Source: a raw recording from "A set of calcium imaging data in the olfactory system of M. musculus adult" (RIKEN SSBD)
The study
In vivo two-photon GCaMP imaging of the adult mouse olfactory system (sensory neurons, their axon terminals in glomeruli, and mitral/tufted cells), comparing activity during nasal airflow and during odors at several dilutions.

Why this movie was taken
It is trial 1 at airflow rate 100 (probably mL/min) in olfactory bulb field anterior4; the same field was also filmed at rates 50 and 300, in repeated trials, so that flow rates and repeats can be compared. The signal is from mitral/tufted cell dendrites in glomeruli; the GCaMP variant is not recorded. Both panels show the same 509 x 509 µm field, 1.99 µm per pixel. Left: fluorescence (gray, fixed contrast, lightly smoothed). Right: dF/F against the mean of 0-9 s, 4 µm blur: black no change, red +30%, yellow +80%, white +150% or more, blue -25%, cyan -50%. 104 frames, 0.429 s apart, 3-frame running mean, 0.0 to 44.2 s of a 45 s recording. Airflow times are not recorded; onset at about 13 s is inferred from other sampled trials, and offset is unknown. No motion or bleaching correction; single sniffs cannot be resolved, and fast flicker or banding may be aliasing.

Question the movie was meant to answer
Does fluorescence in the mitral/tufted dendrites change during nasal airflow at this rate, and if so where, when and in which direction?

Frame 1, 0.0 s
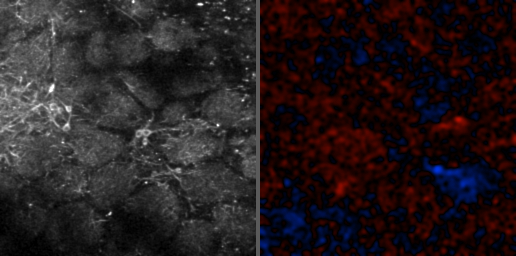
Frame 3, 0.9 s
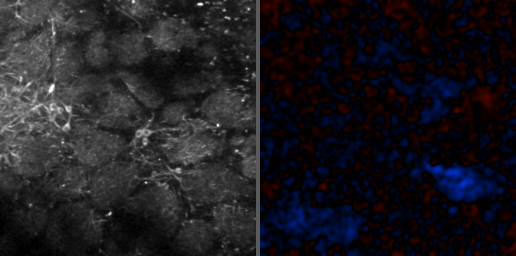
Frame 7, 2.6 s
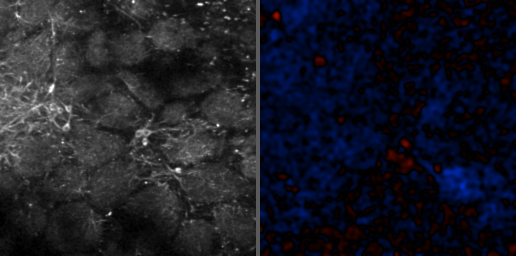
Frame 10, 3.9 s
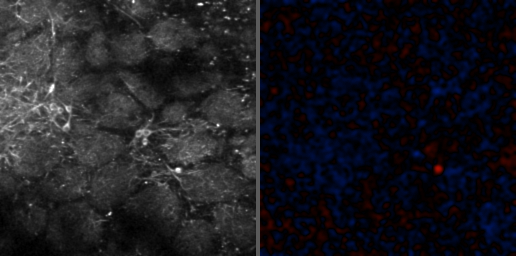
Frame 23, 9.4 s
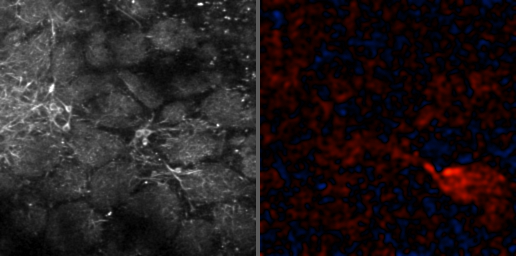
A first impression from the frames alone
A single soma runs in near antiphase to the glomerulus beside it for most of the recording. Seen: the soma is high at 3.4-3.9 s while the adjoining tuft is coming out of its low state, falls below its mean during the tuft's first bout (about 9-14 s), peaks at 17-18 s when that tuft has dropped to baseline, and is below its mean again during the second bout (about 23-29 s) and in several later active frames. It is even below its mean at 13.3-13.7 s, when most of the field is rising. The first frame is an exception, with both low. The notes mention the pieces but not the recording-long pattern. Inference: reciprocal inhibition between this cell and the glomerulus, or a cell suppressed by that glomerulus, would fit. The main rival is a slight shift of a very bright soma, or of the bright branch beside it.

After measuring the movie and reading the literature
Cell and glomerulus: no lasting antiphase
A bright cell body in the mouse olfactory bulb does not keep a lasting seesaw with the glomerulus beside it: in five repeat recordings the opposition is absent outside the airflow response, although just after air is blown into the nose the cell usually turns on late, while that glomerulus is at or below its resting level.

The question is whether a bright cell body at the edge of an olfactory bulb glomerulus is active when that glomerulus is quiet, and the reverse, throughout the recording.

First, what could not be tested and what speaks against my answer. Raw data, breathing traces and any perturbation are missing, so cause is untested. In a faster band, soma and tuft in this trial are significantly opposed over the whole recording (r -0.51, p 0.001). And the tuft's dip after airflow is unusually deep against sham areas in 100_2 and 100_4. A coupling limited to that moment therefore stays open.

The pieces the first reader saw are there: the soma is below its mean at 9-14 s, up at 16.5-19 s (+0.50), low again at 23-28 s, while the tuft is high, at baseline, and high. A lateral shift is unlikely to explain the large changes: motion is at most 0.16 pixel and soma halves agree over the trial (0.90-0.98), though less well in the small events before airflow (0.49 for the lower half). Clipping does not either, as the two panels agree.

A standing antiphase is not supported. Without the airflow epoch the fast-band value drops to -0.20, p 0.135, and the unfiltered one to -0.10 to -0.25, no stronger than for about half the field. Outside airflow, 0 of 5 other trials repeat it: +0.46, -0.13, +0.50, 0.00 and +0.27. By the first reader's own refutation test, the recording-long claim fails. Only three of six trials have the soma in focus.

What does repeat is narrower. In 5 of 6 trials the soma half-rises at 15.9-16.7 s, about two seconds after the field, while the tuft averages 0.00 to -0.26; 300_2 is the exception. About half to two thirds of sham areas also dip then in those trials, so shared stimulus timing may suffice. The soma also shows brief events of its own, clearly rhythmic near four seconds in 100_2, weaker in 100_1 and 100_4 and ordinary in the other three; the field has no matching rhythm, but aliased breathing-locked firing remains possible.

The source paper was not available. The nearest paper opened, Homma and colleagues (PMC3578271), already describes ON, OFF and inhibited juxtaglomerular cells and inhibited cells near inhibited glomeruli. What is left as new is at most one cell with a late airflow response beside a glomerulus at or below baseline.

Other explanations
1. Standing reciprocal inhibition, or glomerulus suppressing the cell: predicts negative correlation outside airflow in repeats; 0 of 5 show it. For it: fast-band -0.51, p 0.001 in 100_1 with airflow included. About 7%. 
2. Coupling or suppression limited to the post-airflow period: fits 5 of 6 trials, and the tuft dip is unusually deep in 2 trials that are not confounded (100_2, 100_4). Against: about half to two thirds of sham areas also dip (25/52, 37/52, 33/52, 35/52, 33/51 in the five trials), and in 100_1, the trial of the claim, the tuft dip is ordinary (-0.003). Before airflow soma and tuft rise together in 100_4 (r 0.67) and 300_2 (0.81). About 30-40%; correlation cannot decide. 
3. Lateral shift of the bright soma: under 3% for the large changes in 100_1; small events before 12.7 s are less well protected (lower half r 0.49). 
4. Axial motion or aliased breathing as the source of soma events: the field shows no matching rhythm (late autocorrelation peak 0.07 or less, late field s.d. 0.6-2.9% versus 8-17% in the soma), and correlation maps are confined to soma and a short process in 100_1 and 100_2. Whole-field motion unlikely (about 5%; higher where the soma is out of focus); breathing-locked firing aliased by the 2.3 Hz scan is untestable without breathing traces.

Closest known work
Nearest opened: PMC3578271 (Homma 2013), single juxtaglomerular cells in vivo with ON, OFF and INHIBITED odor responses, respiration-locked background spiking, and inhibited cells lying near inhibited glomeruli. Same layer and scale; differs in odor stimulus, dye, and no soma-tuft antiphase in the passages read. 
PMC6597857 (opened): diverse inhalation-linked timing in mitral/tufted cells and suppression by clean air in some. Differs in artificial inhalation and time scale. 
PMC7244196 (opened): infra-slow rhythmic projection neurons, but in the accessory bulb. 
PMC13116878 (opened): airflow-dependent basal glomerular activity; no single-cell antiphase in passages read. 
PMC6565375 (abstract only): reciprocal inhibition between glomerular interneurons. 
Left as new: at most one cell with a late airflow response beside a dipping glomerulus; not a new kind of finding.

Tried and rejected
Subpixel registration; soma-half and ring displacement tests; local background subtraction; decoded dF/F panel versus gray panel; lagged correlation (100_1 minimum -0.38 at -1.3 s, no consistent lag); phase-randomised nulls, slow and fast bands; event-triggered tuft average (at the event inside the null band in 5 of 6; 100_3 at its upper edge; in 100_1 -0.029 at 1.7 s before, below the zero-lag null); derivative correlation (-0.05, -0.13, +0.41, -0.10, +0.09, -0.03); tile ranking; rhythm versus control spots; sham-area dips; segment-wise field rhythm. 
Not possible: raw data, faster sampling, breathing and airflow timing, cell identity, perturbation. 
Processing: the 3-frame mean smooths events and inflates autocorrelation but cannot by itself make opposite window averages lasting several seconds; the 0-9 s baseline only sets where zero is, so 'below its mean' is relative. Clipping (51 frames in 100_2) shrinks peaks. Reading one trial and selected frames did favour the antiphase impression. 2D focus changes between trials limit repeats.

